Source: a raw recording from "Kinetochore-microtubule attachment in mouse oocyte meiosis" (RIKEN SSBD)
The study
The authors ask how the stability of kinetochore-microtubule attachments is controlled in space and time during meiosis I in mouse oocytes, including the roles of Aurora B/C kinase, bivalent stretching and kinetochore phosphorylation.

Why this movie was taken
It is one of a set of recordings of oocytes expressing mEGFP-CENP-C, in a session where the Aurora B/C inhibitor AZD1152 was added 3 h after nuclear envelope breakdown. The frame of addition is not recorded, and the set may include untreated controls, so this oocyte's treatment is unsure, although the file name contains "AZD". It is one of two recordings in the session, probably consecutive parts; the stage at the first frame is not recorded. Left: confocal maximum projection of 17 planes 1.5 µm apart; green, mEGFP-CENP-C (kinetochores); magenta, H2B-mCherry (chromosomes). Right: transmitted light, middle plane only. There are 150 frames, about 5.14 min apart, 0 to 766.4 min, at 0.119 µm per pixel in a 30 µm field. Depth is lost in the projection, and microtubules are not labelled. Whole-field jumps are probably microscope re-centring. Images are smoothed with fixed contrast; bleaching is uncorrected; 3 missing frames are black. The recording was not chosen for what it shows and may be uneventful.

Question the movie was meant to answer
How do kinetochores and chromosomes move and arrange themselves over time in oocytes from a session in which Aurora B/C was inhibited?

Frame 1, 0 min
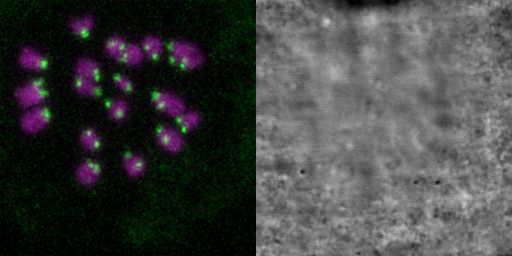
A mouse oocyte in meiosis I has to segregate 20 bivalents, each a pair of homologous chromosomes joined by crossovers and cohesin. H2B-mCherry marks their chromatin and mEGFP-CENP-C their kinetochores. Sister kinetochores normally act together, so each bivalent has two kinetochore units that must attach to opposite spindle poles. In mouse oocytes, a spindle without centrosomes assembles over hours from many microtubule-organizing centres, while Aurora B/C phosphorylates kinetochores and destabilizes attachments. As bivalents stretch, kinetochores move away from the kinase and attachments can stabilize. AZD1152 tests what happens when this destabilization is reduced, though this oocyte may be an untreated control.

The oocyte appears to be in prometaphase, before alignment. Its bivalents are condensed and mostly separate, scattered in a loose ring about 20 µm across with a few inside; fewer than 20 are distinguishable, probably because some overlap in projection. Many outer bivalents, especially on one flank, turn their CENP-C foci toward the interior, and several pairs of foci lie close together on the same side. Close pairs fit bivalents that are not yet stretched, but a bivalent whose homologues lie above one another along depth would look the same, so bi-orientation cannot be judged. The inward orientation resembles the ring-like prometaphase arrangement known in these oocytes, with chromosomes around a forming spindle. The smoother, granule-poor cytoplasm here fits a spindle or former nuclear region, but without labelled microtubules neither spindle nor attachments can be confirmed.

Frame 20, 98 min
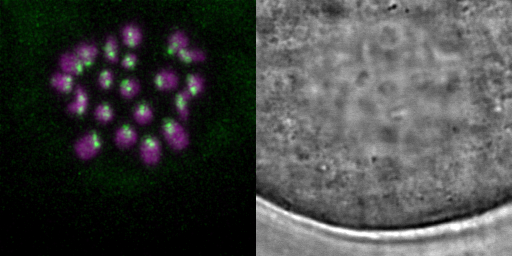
The bivalents are gathering from a scattered prometaphase ring into a compact array, probably a forming metaphase plate seen roughly along the spindle axis. About 20 can now be distinguished, evenly spread over a disc that has shrunk from about 22 to 18 µm. A straggler with its CENP-C foci turned inward joined the group between 51 and 67 min, and a crowd of kinetochores on one flank then loosened as its bivalents spaced out.

Earlier, several small bivalents carried a CENP-C focus at each end; now most pairs project close together near the chromatin centre, while rim bivalents keep their foci inward and their chromatin outward. Bivalents turning toward the optical axis would do this, and so would rotation of the whole spindle. Homologue axes lying along depth can hide stretching, so close foci do not mean that bivalents are not bi-oriented. No homologues have separated. Congression alone does not reveal whether Aurora B/C is inhibited, and the oocyte cortex entering view may reflect re-centring rather than spindle migration.

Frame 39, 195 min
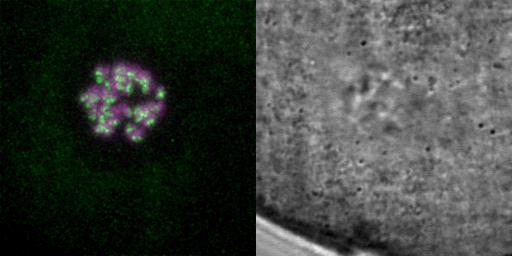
The bivalents first align more clearly on one spindle axis, then the oocyte probably enters anaphase I between 180 and 195 min. From 98 to 180 min the array tightens slowly, from about 18 to 16 µm. CENP-C pairs, earlier about 1 µm apart in projection, become clearer and often wider, and neighbouring pairs turn together. This fits bi-oriented bivalents on one tilting spindle, although tilt and stretching both widen the projected gap.

Within the last 15 min, the chromatin draws into a roughly 10 µm ring, and CENP-C foci spread over it no longer form obvious pairs per bivalent. Such abrupt compaction after slow change suggests that separase has cleaved arm cohesin and homologues are moving poleward along the line of sight. Two overlapping sets, or one set with sister kinetochores resolved, could give this view. Tighter packing of intact bivalents is not excluded: two separated masses are not visible, and neither is a polar body. The timing alone cannot show Aurora inhibition.

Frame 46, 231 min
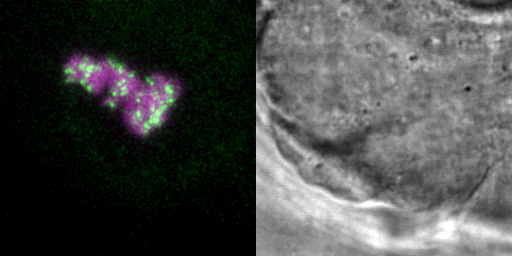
The oocyte is now segregating its chromosomes, and its cortex folds in around them, probably to form the first polar body. A cortical fold appears at 206 min, and by 216 to 226 min membrane outlines a rounded lobe about 20 µm wide around the chromatin. A fainter, probably deeper chromatin set emerges from behind the first at 211 min and is distinct at 216 min, which supports anaphase I; whether the homologues had already parted by 195 min, hidden along depth, remains unsure. Before then, roughly 40 crisp CENP-C foci, many in close pairs, could be the sister kinetochores of one set, with the other deeper.

At 216 and 231 min, many foci in one set lie on the side facing away from its partner, with chromatin trailing behind, as expected if kinetochores lead the arms poleward. The two masses change their relative positions within minutes and overlap at 226 min, so the spindle, or the whole oocyte, is probably rotating. By 231 min they lie side by side over about 14 µm. Chromatin still bridges the sets in projection, so overlap, trailing arms or laggards are all possible. The clefts beside the lobe suggest furrowing, but completed cytokinesis, which Aurora inhibition can impair in other studies (PMC3937256), is not established.

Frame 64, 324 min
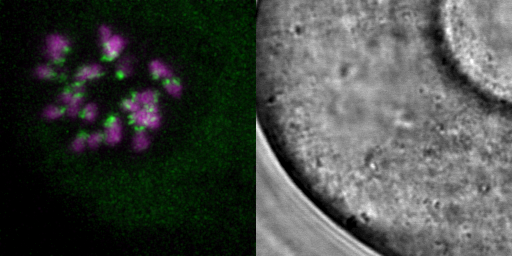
The oocyte's two chromosome sets draw apart and then collapse back together, so its first division probably fails. The bridged sets stretch from about 14 µm at 231 min to 18 or 19 µm at 242 min, then shorten to about 13 µm by 262 min and merge in projection. The furrow goes at the same time: its last cortical fold is at 237 min, and the visible outline is smooth from 242 min. Tilting could shorten the array, but a vanished furrow and reunited sets together make failed polar body extrusion the better reading. In other mouse oocytes, AZD1152 or loss of Aurora B/C activity lets a polar body start to form and then retract (PMC3937256), so this fits inhibition without proving it.

From about 273 min the chromosomes disperse through shared cytoplasm, spanning about 27 µm by 309 min, then regroup into a loose ring about 17 µm across, with one dense cluster. Many now carry paired CENP-C foci at one end, as expected of dyads with separating sister kinetochores, which supports homologue separation, though overlap prevents a count. Ring members often turn their foci inward, as in the early prometaphase ring.

Chromatin stays condensed, so the oocyte has probably entered a meiosis II-like state with a spindle reassembling. The rounded body nearby resembles one already in view before anaphase, so it is probably an older inclusion and not a polar body.

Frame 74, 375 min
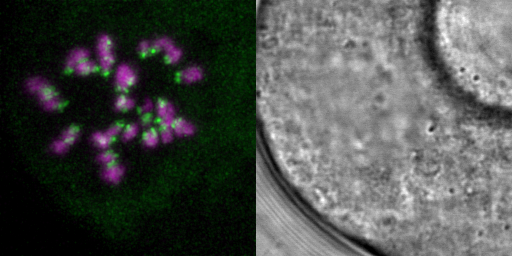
The oocyte's chromosomes are still moving as if a spindle is reorganizing, and they have not settled into a plate. The dense cluster loosens, and by 350 min two groups face each other across a clear channel. By 360 min they form an open ring about 19 µm across, with most CENP-C foci inward and arms outward. This suggests that microtubules pull kinetochores toward the interior while the arms trail or are pushed outward, although neither is visible.

The ring does not last: by 375 min a chain of chromosomes crosses its middle and the group spans about 21 µm. At 339 min a chromatin thread about 6 µm long fits a chromosome under tension, but two overlapping ones could look alike.

Persistent disorder fits poor correction of attachments under Aurora inhibition, but also slow spindle assembly. Only about 20 to 25 chromosome bodies are distinguishable; 40 dyads would be expected if both sets stayed inside, so overlap must hide many, or my failed-cytokinesis reading is wrong.

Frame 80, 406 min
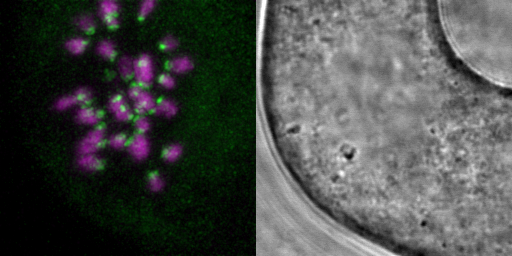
The oocyte's chromosomes are still moving, but they are converging on a shared centre rather than forming a plate. From 381 to 391 min the open interior begins to fill as a chain of chromosomes thickens across it. By 401 min a knot crowded with CENP-C foci has formed, while most surrounding chromosomes point their foci inward and their arms outward. Mouse chromosomes are telocentric, so this is how dyads should look if microtubules draw their kinetochores toward a common focus and the arms are pushed away. A poorly separated or monopolar spindle could do this, as could a bipolar spindle seen end-on.

The group lengthens to over 22 µm and narrows to about 16 µm, with outliers persisting on its flank, some at the field's edge. Many dyads show two foci side by side at one end, so sisters are not visibly pulled apart. About 25 to 30 bodies are now distinguishable, modestly favouring retention of both sets. Aurora inhibition could hinder bi-orientation, but this disorder cannot prove it.

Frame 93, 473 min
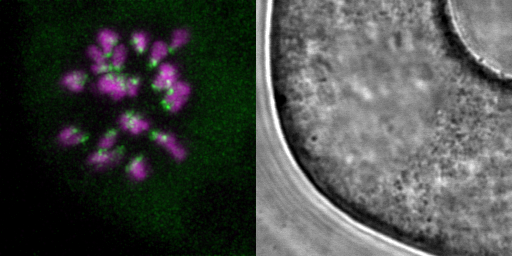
The oocyte still does not hold its chromosomes in a plate: the convergence I described at 406 min was transient. By 417 min the central knot has opened, and by 442 min the chromosomes line an empty interior, with the upper arc's CENP-C foci facing into it. A chain crosses the middle again at 453 and 463 min, and by 473 min an upper cluster and a sparser lower group face each other across a gap.

The group does draw in, from over 22 µm long to about 18 by 15 µm, as outliers rejoin, so some force still confines it. One chromosome about 5 µm long points its foci inward and trails its arm outward, as if pulled by its kinetochores. This repeated gathering and opening probably reflects a spindle that cannot hold stable bi-orientation, although spindle rotation would also reshape the projection.

Only about 18 to 20 bodies are now distinguishable, and faint ones at 442 and 453 min may lie at the edge of the imaged depth. Overlap and lost depth can only lower such a count, so this figure neither confirms retention of both sets nor cancels the higher count at 406 min.

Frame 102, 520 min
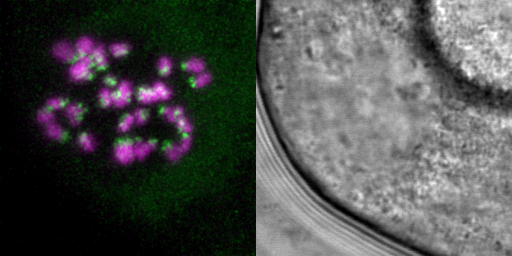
The oocyte's chromosomes briefly take on a clear radial order, then lose it, so they still lack a stable metaphase plate. By 489 min the group stretches to about 23 µm, with upper members and a lower flank pointing their CENP-C foci toward the interior. By 504 min it has rounded to about 18 µm, and most rim chromosomes hold their foci inward and arms outward, while several inner ones appear end-on. This fits kinetochores pulled toward a common centre, probably by a monopolar or poorly separated spindle, though a tilted bipolar spindle could look similar.

By 520 min the rosette has broken into clusters spanning about 20 µm, with CENP-C foci facing various ways. Curved chromatin with foci near both ends could be a dyad with its sister kinetochores pulled apart, or neighbours touching by their arms.

Roughly 22 bodies are distinguishable, though overlap makes this a minimum. The neighbouring rounded body now looks granular, probably because the focus shifted. It carries no H2B and is probably an inclusion older than the division, so it gives no sign of a polar body.

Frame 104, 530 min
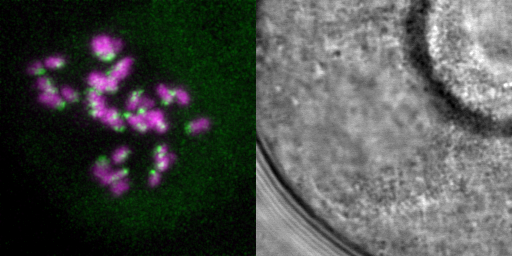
The oocyte's chromosomes are regrouping without settling into a plate. They remain in separate clusters at 525 min; by 530 min, several inner clusters have joined into a bent chain about 10 µm long. Other chromosomes stay on both sides, and a clear gap isolates a lower group, so the whole set widens from about 15 to 19 µm across its shorter dimension. CENP-C foci within the chain face several directions, so it is not convincingly bi-oriented.

Some outliers are more ordered: the upper one and the isolated one on the right keep their foci inward at 525 and 530 min, probably because microtubules hold their kinetochores. The curved chromatin seen at 520 min persists at 525 min with several foci along its length, then gives way to a shorter column, favouring touching neighbours over one stretched dyad.

Such rapid rearrangement suggests short-lived or unbalanced attachments, but rotation along depth could contribute, and it does not reveal whether Aurora B/C is inhibited.

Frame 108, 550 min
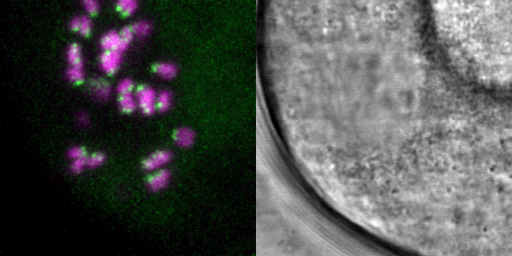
The oocyte's chromosomes still form only temporary assemblies. The bent chain seen at 530 min breaks by 535 min, another oblique chain forms by 540 min, and by 545 min several chromosomes surround a small central space with many CENP-C foci facing into it. This fits kinetochores drawn toward a shared microtubule focus, but it disperses by 550 min. A fading chromosome at its centre probably moves toward the edge of the imaged depth, so rotation may contribute.

The set also elongates and narrows, from about 19 by 21 µm to at least 22 by 15 µm, with some chromosomes cut off by the field. The gap to the lower group widens from roughly 2 to 4 µm. That group stays separate, so pulling forces are probably not shared evenly.

One cluster is more persistent: by 550 min it becomes three side-by-side bodies, two with foci near opposite ends. This could be local bi-orientation of unresolved bivalents, or dyads touching arm to arm, so homologue separation may be incomplete.

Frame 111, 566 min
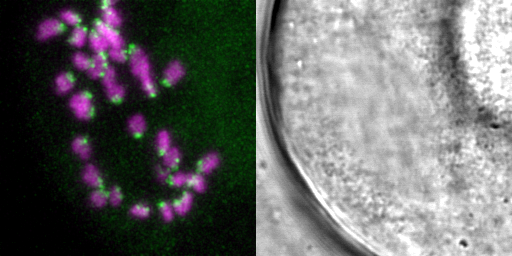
The oocyte's chromosomes spread into a long array with an open lower arc, still without a metaphase plate. The upper cluster persists, but the lower group grows from about six distinguishable bodies to more than ten, and by 566 min many of its CENP-C foci face the empty interior. The whole set spans at least 25 by 21 µm. This probably reflects a large, disorganized spindle region, although rotation may also have brought hidden chromosomes into the imaged depth.

Two slender columns form side by side below the upper cluster. One can probably be followed from the middle of the three bodies I noted at 550 min: the foci at its ends move from about 2.5 to 6 µm apart while chromatin stays continuous between them. Opposing pulls on an unresolved bivalent would do this. Other bodies touch the column at 561 min, however, so tilting, a change of identity, or dyads joined by their arms could look similar. Nearby chromosomes keep their foci at one end, as expected of dyads.

About 28 bodies and roughly 55 CENP-C foci are now resolved. One set of 20 dyads has only 40 sister kinetochores and showed no such number before anaphase, so both sets were probably retained. Sister chromatid separation could raise the number of bodies but not of foci.

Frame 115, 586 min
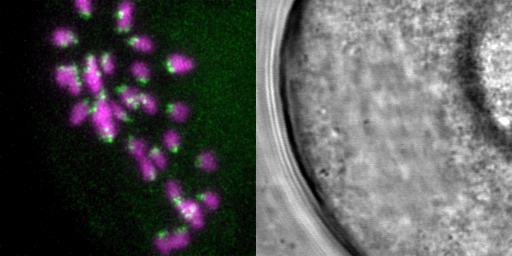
The oocyte still cannot hold its chromosomes in a plate, and the open lower arc I described at 566 min is gone. By 571 min the arc has broken into separate groups on two sides of the gap. By 586 min one flank has emptied and most chromosomes lie in a loose oblique band, cut off by the field at both ends, so they span nearly 30 µm or more. The missing flank may have rejoined the others, rotated behind them or left the imaged volume.

The lengthened body stays about 6 µm long to 576 min beside a shorter parallel one, both with CENP-C foci at the same end. By 586 min a thicker body of about 5 µm remains, perhaps the two overlapping. Lengthening has stopped without visible separation, as expected if a linked pair resists opposing pulls, though touching dyads remain possible.

Many other chromosomes keep their foci at one end but face different ways, suggesting no single shared spindle axis.

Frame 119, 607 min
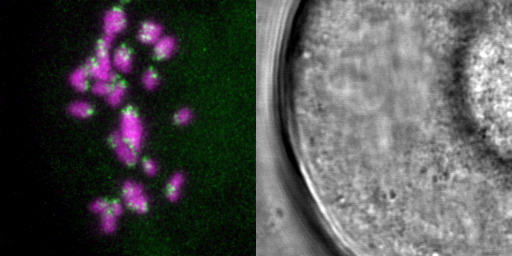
The oocyte's chromosomes remain unaligned, but their oblique band turns and narrows, taking its lateral spread from about 20 to 14 µm by 607 min. The lower, right-hand members draw toward the rest between 597 and 602 min, and distinguishable bodies fall from about 27 to 20. Forces within the spindle region may be gathering them, but rotation that stacks chromosomes along depth would do the same. The array is still at least 27 µm long, too dispersed for a normal plate.

The thick body keeps CENP-C foci near both ends to 597 min, lines up with a slender neighbour in a chain about 8 µm long at 602 min, then lies partly alongside another body at 607 min. Its upper end carries at least four foci, more than the two sister kinetochores one homologue would supply. It is therefore probably several associated chromosomes, which weakens my reading of a single stretched bivalent.

Several flank chromosomes point their foci toward the band, while others face elsewhere, so a shared spindle axis remains unproven.

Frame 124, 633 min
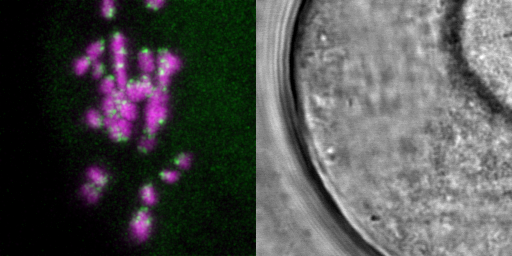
The oocyte's chromosomes briefly line up side by side and then crowd together, but still do not form a plate. Between 617 and 628 min several bodies lengthen or stack parallel to the long axis of the set, including a slender column at least 9 µm long with CENP-C foci along it, so probably several chromosomes end to end. By 633 min the column has shortened and many chromosomes pack into an assembly about 14 by 12 µm. The parallel order suggests microtubules sharing an axis locally, though rotation could bring it into view. A lower group stays apart, several with foci toward the assembly, and others are cut off at the opposite edge.

The thick body parts from its fainter neighbour by 612 min and reaches nearly 7 µm by 622 min, with foci at both ends. My 607 min view therefore included overlap, and an unresolved, stretched bivalent is again possible, although its several end foci and forked upper end also fit a bundle. It does not visibly separate.

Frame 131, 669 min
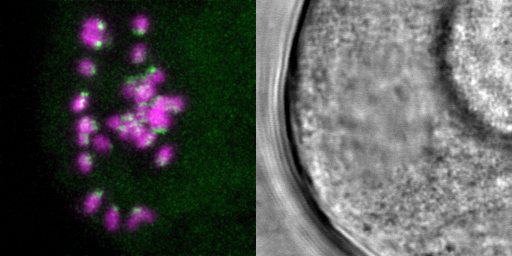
The oocyte's chromosomes split into two behaviours: some gather in a compact central cluster, while others line up singly around it. The 633 min assembly first rounds up, then loosens by 643 min. By 658 min a cluster about 9 µm across has formed, facing a spaced row of chromosomes a few micrometres inside the cortex, which persists to 669 min. With the lower group, the row makes an arc about 25 µm long, bordering smoother, granule-poor cytoplasm.

Most arc members point their CENP-C foci toward the interior, with arms outward. Their kinetochores probably attach to microtubules from within a shared spindle region, while arm-directed forces or the spindle boundary hold the chromosomes out. The cluster's foci point in many directions, so it is not a convincing plate, and rotation may contribute.

The slender column gives way to separate clumps, supporting several chromosomes end to end. The thick body merges into the cluster, leaving its identity unresolved. Failure to gather all chromosomes fits impaired attachment correction, but does not establish Aurora inhibition.

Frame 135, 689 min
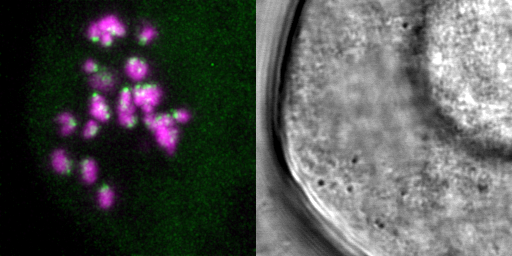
The oocyte's chromosomes abandon the two-part arrangement I described at 669 min, so neither the row near the cortex nor the central cluster was a stable attachment state. The set first spreads lengthwise, from about 26 to 29 µm at 674 to 679 min, while the cluster loosens and splits into several clumps. By 684 min these lie in a transverse band about 15 µm wide, which breaks up by 689 min. Row members meanwhile join neighbours or drift apart, and the set shortens to about 23 µm while widening from about 14 to 17 µm. Extension followed so quickly by shortening suggests that no steady spindle length confines the chromosomes, though tilt could contribute.

Some kinetochore order remains: the upper group gathers more chromosomes and keeps several CENP-C foci toward the interior, probably held by microtubules there. At 689 min a rod has foci about 4 µm apart near its ends, compatible with opposing pulls on linked chromosomes, but it emerges from a clump and may be several bodies. The brief band is not a convincing plate, and faint chromosomes near the edge of the imaged depth keep rotation possible. Chromatin stays condensed, so no exit from M phase is apparent.

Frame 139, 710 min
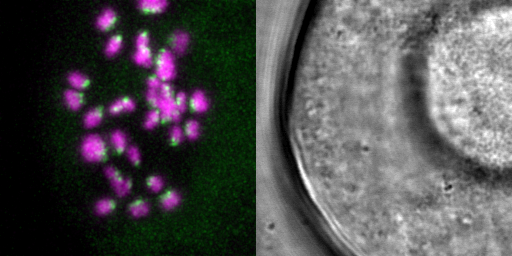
The oocyte's chromosomes gather briefly, then spread again with their rim order restored, still without a plate. The set shortens from about 23 to 20 µm by 694 to 700 min, then lengthens within 10 min to more than 25 µm, with the upper chromosome cut off. The upper clump strings out and separates into single bodies, while a nearly empty lower region gains a row of chromosomes by 705 min. Rotation bringing hidden members into view would explain part of this.

From 705 min most left-hand and several lower and right-hand members hold their CENP-C foci inward, probably because microtubules from a shared interior pull their kinetochores. Others inside point elsewhere. A crowded column about 9 µm long persists with foci along it, probably several chromosomes rather than a plate.

The 689 min rod can no longer be identified, so its linked-pair reading gains no support. About 25 to 28 bodies are now distinguishable, again favouring retention of both sets unless some sisters have separated.

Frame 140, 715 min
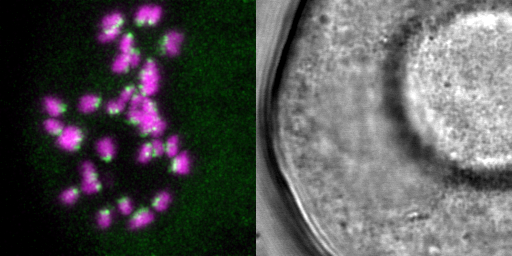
The oocyte's chromosomes keep the rim order that returned by 710 min, but still do not form a plate. They surround a clearer lower space, and most left-hand, lower and right-hand members turn their CENP-C foci toward it, with arms outward. Microtubules from a shared interior probably still pull these kinetochores. The set remains about 26 by 17 µm, and its uppermost chromosome is now fully visible, largely because the whole oocyte shifted in the field. About 28 bodies are distinguishable, still favouring retention of both sets.

The crowded column persists at about 9 µm, with foci at several edges, so it still looks like an aggregate rather than aligned pairs. Beside it, a slender body has foci about 3 µm apart at opposite ends, two of them side by side at one end. A similar body at 710 min had its foci about 1.6 µm apart. A linked pair being stretched could explain this, but so could tilting, two touching dyads or a different chromosome.

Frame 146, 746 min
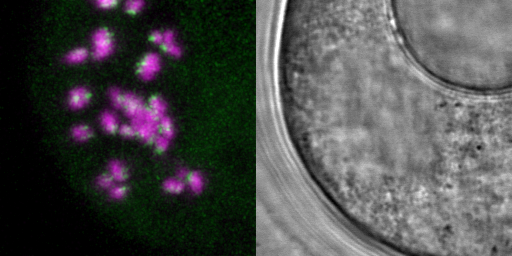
The oocyte's chromosomes first keep their ring, then lose it as more of them gather into one central cluster, still without a plate. At 720 min a ring about 13 by 15 µm encloses a clear space, with many CENP-C foci facing inward. It opens by 725 min as its lower right flank empties, so the inward pull that probably ordered it was not lasting.

The crowded column splits into two clumps by 720 min, supporting an aggregate. The lower one enlarges to about 10 µm long by 746 min. A left-flank clump, its foci facing the cluster, lengthens by 736 min and is gone by 746 min, probably drawn in. The cluster's foci point in many directions, so gathering has not brought bi-orientation.

Distinguishable bodies fall from about 28 to about 20, most simply by stacking; a focus change leaves rotation or depth possible. The slender body with foci at both ends is lost by 720 min, so its stretching remains unproven. Chromatin stays condensed, as in M phase.

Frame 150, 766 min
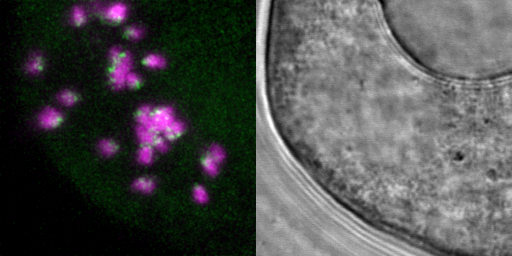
The oocyte ends the recording with its chromosomes still unaligned: one core compacts while the others spread around it. The central cluster shrinks from about 10 µm long to about 7 by 6 µm, while the whole set widens from roughly 16 to 23 µm. The lower left clump loosens by 751 min and becomes separate bodies by 756 min; one then moves up against the cluster. Other left-hand chromosomes come closer to the cortex.

Several left-hand chromosomes keep CENP-C foci toward the interior, and a column above the cluster turns a row of foci back toward them by 766 min. Kinetochores facing across the same clear space suggest microtubules converging there, although rotation or faint members shifting in depth could contribute. The core's foci still face many directions, so compaction is not bi-orientation.

Condensed chromatin and no plate or second segregation hours after probable anaphase I fit a prolonged meiosis II-like state. Defective attachment correction could cause this, but Aurora inhibition remains unproven here.

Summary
In mouse meiosis I, microtubules must attach the two kinetochore units of each bivalent to opposite poles before homologues separate. Aurora B/C destabilizes wrong attachments. This oocyte began with condensed bivalents scattered in a loose ring (0 min), many outer ones turning their CENP-C foci inward. Over 98 to 180 min they gathered into a tightening disc, probably a metaphase plate seen near its axis. The chromatin compacted abruptly by 195 min, and two masses were distinct at 216 min, so anaphase I probably occurred. The cortex folded in from 206 min and outlined a lobe, but the last fold was at 237 min and the visible outline was smooth from 242 min. The chromosome sets stretched to 18 or 19 µm at 242 min, then fell back together by 262 min. From about 273 min they scattered through shared cytoplasm. Polar body extrusion therefore probably failed.

For the remaining eight hours, chromosomes stayed condensed and repeatedly formed rings, chains and clusters, often with foci inward (375, 504, 669, 715 min), but never a lasting plate. At 766 min a compact core remained among scattered chromosomes, fitting a prolonged meiosis II-like state.

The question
The movie answers partly. It shows arrangement over time: inward-facing kinetochores in a ring (0 min), gathering into a disc (98 to 180 min), probable segregation (195 to 242 min), collapse and dispersal (247 to 309 min), then transient order without alignment (375 to 766 min). Kinetochores often led toward a shared interior while arms pointed outward, clearest at 504 and 669 min.

It does not show what Aurora B/C inhibition does. This oocyte's treatment is unsure, the frame of addition is not recorded, and microtubules are unlabelled. A retracting polar body is known from mouse oocytes given AZD1152 or lacking Aurora B/C activity (PMC3937256), so the failed division and late disorder fit inhibition. Another oocyte from the session separated its chromosomes at about the same time, kept its furrow and later held an ordered array, but its treatment is also unrecorded, so it cannot serve as a control. Projection and rotation limit claims about stretching and bi-orientation.

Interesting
1. The oocyte retains inward kinetochore orientation without alignment for hours (375, 504, 669, 715 min). Microtubules may converge on a monopolar or poorly separated spindle while arms are pushed out. The orientation is fairly certain, its cause is not. Tubulin and pole markers, imaged in 3D in treated and control oocytes, would test this.

2. The oocyte's furrow vanishes as its separating chromosome sets reunite (237 to 262 min). About 55 to 60 CENP-C foci are later resolved (566, 633 min), more than the 40 sister kinetochores of one set. Cytokinesis probably failed, retaining both sets. Confidence is moderate, because foci overlap and the whole oocyte is not in view. The neighbouring rounded body is not evidence for a polar body, since a similar one was in view before anaphase. Whole-oocyte stacks with a membrane marker and chromosome counts would decide.

3. A body with CENP-C foci at both ends seems to lengthen, its foci moving from 2.5 to 6 µm apart (550 to 566 min), and a thick body is nearly 7 µm long at 622 min. Either could be an unresolved bivalent under opposing pulls. Confidence is low, because touching neighbours make identity uncertain and bundled dyads look similar. 3D tracking, chromosome-specific FISH and Rec8 staining could distinguish these.

